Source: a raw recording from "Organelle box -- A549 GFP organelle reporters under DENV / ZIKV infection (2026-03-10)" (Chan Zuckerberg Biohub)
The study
Live A549 human lung adenocarcinoma cells, each well carrying one GFP-tagged marker (NPM1, H2BC21, ACTB, SLC3A2 or G3BP1), were imaged in 3D every 6 h on a spinning-disk confocal, in two uninfected wells, one Dengue-infected well and one Zika-infected well.

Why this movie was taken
It is one of 16 fields from Dengue well C4 with the SLC3A2 marker, part of a collection made to follow organelle reporters and label-free cell appearance with and without virus. It was not chosen for what it shows. Left panel: GFP-tagged SLC3A2, a plasma membrane marker, as a maximum projection that may not span the whole cell depth; gamma 0.7, fixed contrast, brightest parts may saturate. Right panel: label-free phase of the same field, one plane, reconstructed from brightfield. 0.353 µm per pixel. Four frames, at 0, 6, 12 and 18 h after the first; filming began a few hours after virus was added, exact delay and dose not given. No channel reports which cells are infected. Cells can move, divide or detach unseen between frames. Bleaching, drift and focus are uncorrected. Fields of one well may overlap and are not independent replicates.

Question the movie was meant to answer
In a Dengue-exposed well, do the plasma membrane marker, cell shape, cell number or phase appearance change over 18 h, and if so how, compared with uninfected wells?

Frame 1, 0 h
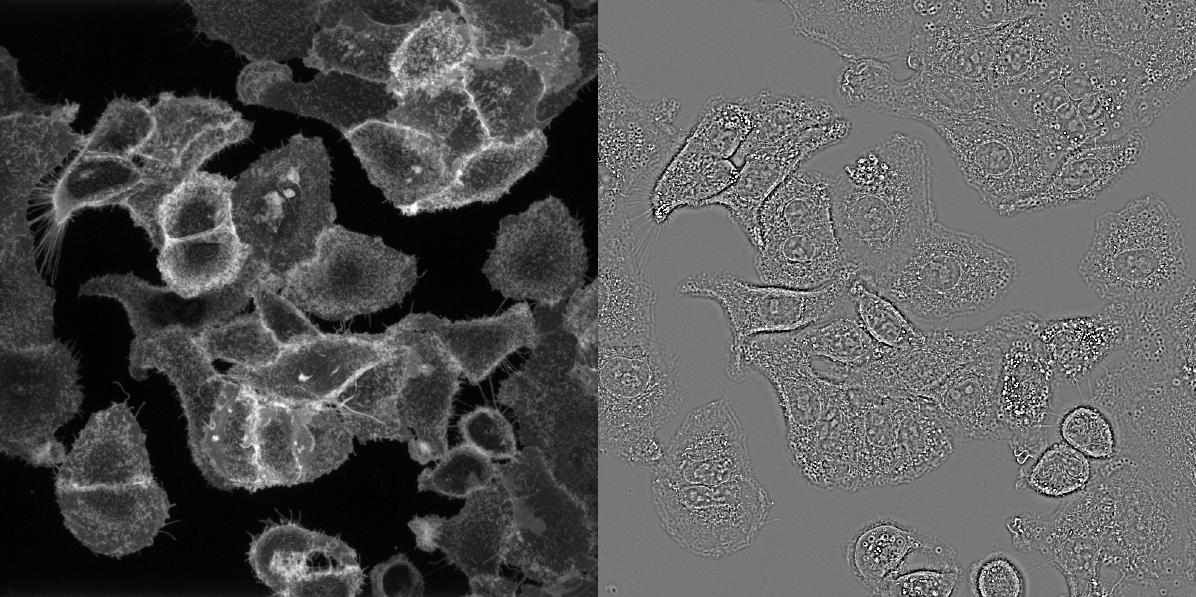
These A549 cells, an epithelial line from a lung adenocarcinoma, carry GFP on SLC3A2 (CD98 heavy chain), a glycoprotein known to escort amino-acid transporters such as LAT1 and xCT to the plasma membrane and to associate with integrins (PMC10562705). The reporter therefore follows the cell surface and, in part, its traffic through endosomes. Dengue is known to enter by endocytosis, replicate on ER membranes and leave through the secretory pathway, so the experiment asks whether infection alters this surface, cell shape or survival.

A few hours after exposure, the culture looks largely healthy and subconfluent: spread cells form islands separated by bare substrate, with nuclei and nucleoli clear in phase. SLC3A2 outlines the cells and is strongest at contacts, where two membranes meet and stand upright. Fine speckles and short ridges suggest microvilli, and smooth patches at some borders already suggest overlapping lamellae. Free edges bear filopodia, and the left island pulls out a long fan of retraction fibres toward its neighbour. Expression differs between neighbours. A few cells hold bright internal patches; in one, the largest lies over the nucleus and only smaller bodies touch a cluster of phase granules, so they could be endosomal or lysosomal compartments, or folds of the upper surface. Among the compact, rounded cells, two of similar size touch at lower right and may be recent daughters; others could be mitotic, loosely attached or stressed. Nothing here identifies infected cells, so this is a baseline.

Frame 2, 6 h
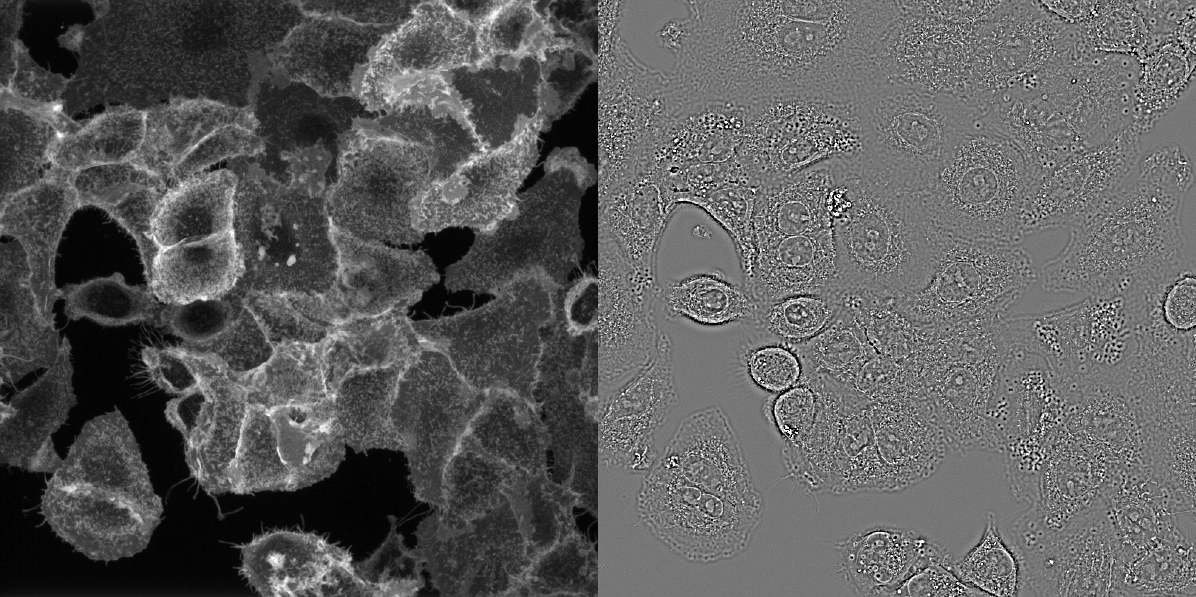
The culture is closing up: over six hours cells spread and migrate into bare substrate, raising the covered part of the field from about 71% to 84%, and separate islands join into a more continuous sheet. In the upper centre, cells from both sides have advanced until only small gaps remain, and the once isolated cell at the right now borders flattened neighbours. The left island has met cells beside it, and its fan of fibres is gone. Spreading probably relies on actin-driven protrusion and integrin adhesion. In the upper island, ragged, broad SLC3A2 patches have extended along contacts, probably overlapping lamellae.

Rounding is reversible here. Where the touching rounded pair sat at lower right, two flat cells now share a contact, so the pair has probably re-spread, as daughters do after mitosis. A new touching rounded pair stands at the edge of the lower island, and two compact, dim cells lie where one elongated dim cell lay by the left gap, both possibly unseen divisions.

SLC3A2 stays mainly at the surface, with microvillus-like speckles and no general shift inward. The cell with internal patches still holds compact bright bodies, but they now lie across the nucleus from the phase granules, so the two are probably different structures. Some cells contain conspicuous round granules, possibly lipid droplets or lysosomes, but similar cells existed at 0 h. None of this is specific to Dengue.

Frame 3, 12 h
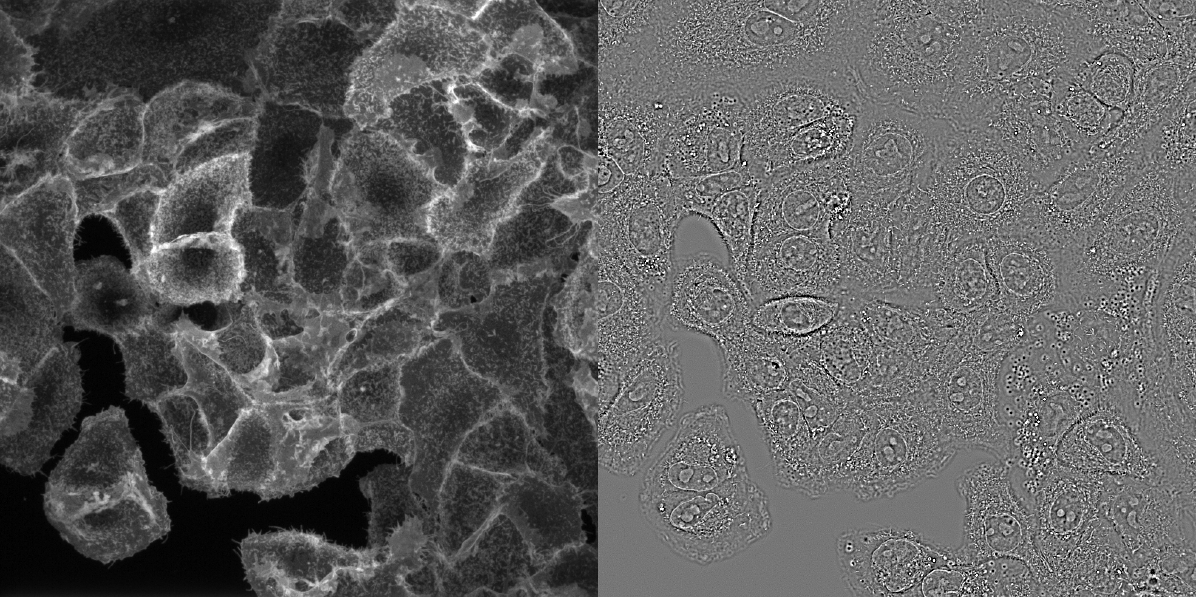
The cells keep spreading and crowding, covering about 91% of the field and closing the gaps on the right into a nearly continuous sheet with only pinholes left, while wider bare areas persist at lower left. Broad, smooth SLC3A2 patches and ragged borders suggest that lamellae slide over or under neighbours. Thin branching strands beside one cell at the right are probably retraction fibres, so cells are still moving within the sheet.

Compact cells again appear to re-spread: the rounded pair at the edge of the lower island is gone and flat cells with clear nuclei fill its place, the narrow cell beside the left gap is now broad, and flattened cells occupy the former position of the ring-shaped cell at the right edge. Its neighbour by the gap remains a tall spindle. Near the centre, two small cells with adjacent nuclei lie where one larger cell stood, possibly daughters of an unseen division, though a neighbour may have moved in. In the upper cell of the bright left pair, the nucleus has widened from about 11 to 13 µm, as a nucleus does when a cell grows toward division, although flattening could do the same.

SLC3A2 remains at the surface. The central bright bodies are gone, while the phase granules persist at the edge of the bright neighbour, further separating the two. Granule-rich cells remain, but rounding and loss are not increasing, so no Dengue-specific damage is evident.

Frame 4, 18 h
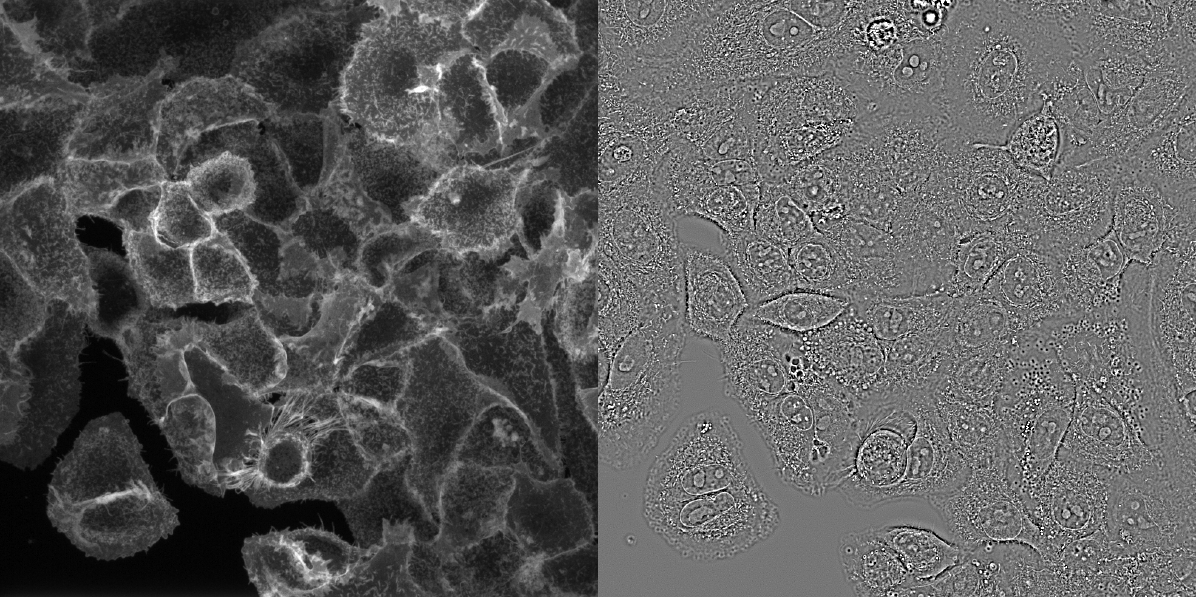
The sheet has nearly stopped gaining ground but keeps remodelling, and individual cells round up within it. At the lower margin one cell has contracted into a compact SLC3A2-rimmed ball, leaving a fan of retraction fibres that mark where it was attached. Mitotic rounding is possible, but phase shows no clear chromosome plate, and interphase cells losing adhesion are known to leave such fibres too (PMC10165398). Beside it, a cell that was speckled at 12 h now has a smooth, faint SLC3A2 surface. Phase still shows a pale nucleus with nucleoli inside it, and dark vacuole-like clusters at both ends, so it has probably lost its microvilli and may be injured or dying.

Near the left gap, four compact bright cells, each with a nucleus, occupy the place of the two large bright cells, suggesting unseen divisions, though rearrangement is not excluded.

SLC3A2 has dimmed in many places: about 10% across the sheet, and about 30% in the isolated lower-left pair, whose signal had held up until 12 h. Less surface protein, bleaching or a shifted imaging depth could each explain this. One cell at lower right has gained a bright SLC3A2 cluster over its nucleus, but there is no general inward shift.

In phase, a shrunken, granular cell with thin processes at upper right and dark round bodies at the top may be dying cells or debris. These are few, and nothing ties them or the dimming to Dengue without an infection marker.

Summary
SLC3A2, the CD98 heavy chain, is known to support amino-acid transport and integrin signalling, and its GFP tag mainly traces the A549 cell surface here. At 0 h, spread cells formed islands separated by bare substrate, with strong SLC3A2 at contacts and microvillus-like speckles elsewhere. Covered area rose from about 71% to 84% by 6 h and 91% by 12 h, then stayed level, as cells spread, probably by actin protrusion and integrin adhesion, and islands merged. Broad, smooth patches suggested overlapping lamellae. Rounded pairs seen at 0 and 6 h were each replaced by flat cells, so rounding was largely reversible and probably often mitotic. By 18 h four compact bright cells stood in place of two near the left gap, and one cell at the lower margin had rounded up over retraction fibres. Its neighbour had lost its surface speckle beside vacuole-like clusters, and a shrunken cell and dark bodies were evident in phase. Throughout, most nuclei looked intact and SLC3A2 stayed largely at the surface, though it dimmed from 12 to 18 h.

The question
Partly. In this Dengue-exposed field, visible nuclei rose from roughly 40 to 55 by eye, though immigration and division cannot be separated. Two other Dengue fields and three uninfected fields, viewed for comparison, also gained cover over 18 h. Uninfected cells likewise show rounding, retraction fibres, overlapping lamellae, bright internal SLC3A2 clusters, granule-rich cells and a few blebbed cells, so none of these is specific to virus. One difference is worth following: between 12 and 18 h local SLC3A2 signal fell in all three Dengue fields (by about 11, 3 and 17%) but not in the uninfected ones (up 1 to 4%). Cover also gained little in the Dengue fields over that interval (4 percentage points at most, against 9 to 11), although this field was already nearly full. The Dengue fields share one well, focus and bleaching are uncorrected and infected cells are unmarked, so neither difference can be assigned to Dengue. Widespread cytopathic damage is not evident.

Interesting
1. A tall, spindle-shaped cell is clear in phase beside the left bright cells from 6 h, where SLC3A2 is weak over its body yet above bare substrate. Other raised or rounded cells also look like SLC3A2 rings with dark centres, so the projection probably misses their upper surface, though low expression is possible. The mismatch is fairly certain, its cause is not. Full z-stacks and CD98 antibody staining would separate these.

2. The bright pair keeps high SLC3A2 through 12 h, one of its nuclei enlarges, and the four cells in its place at 18 h are similarly bright. Daughters may inherit their expression level. Confidence is moderate because divisions were unseen. Imaging every 10 minutes with a nuclear marker would test lineage.

3. The isolated lower-left pair, recognisable in every frame, loses about 30% of its SLC3A2 signal between 12 and 18 h while staying attached and keeping similar outlines. Lower surface SLC3A2 could reflect reduced synthesis or turnover, possibly through infection, but a shifted imaging depth could do the same. Confidence in a viral link is low. Full z-stacks, surface CD98 staining and Dengue NS3 staining, with more wells, would test it.

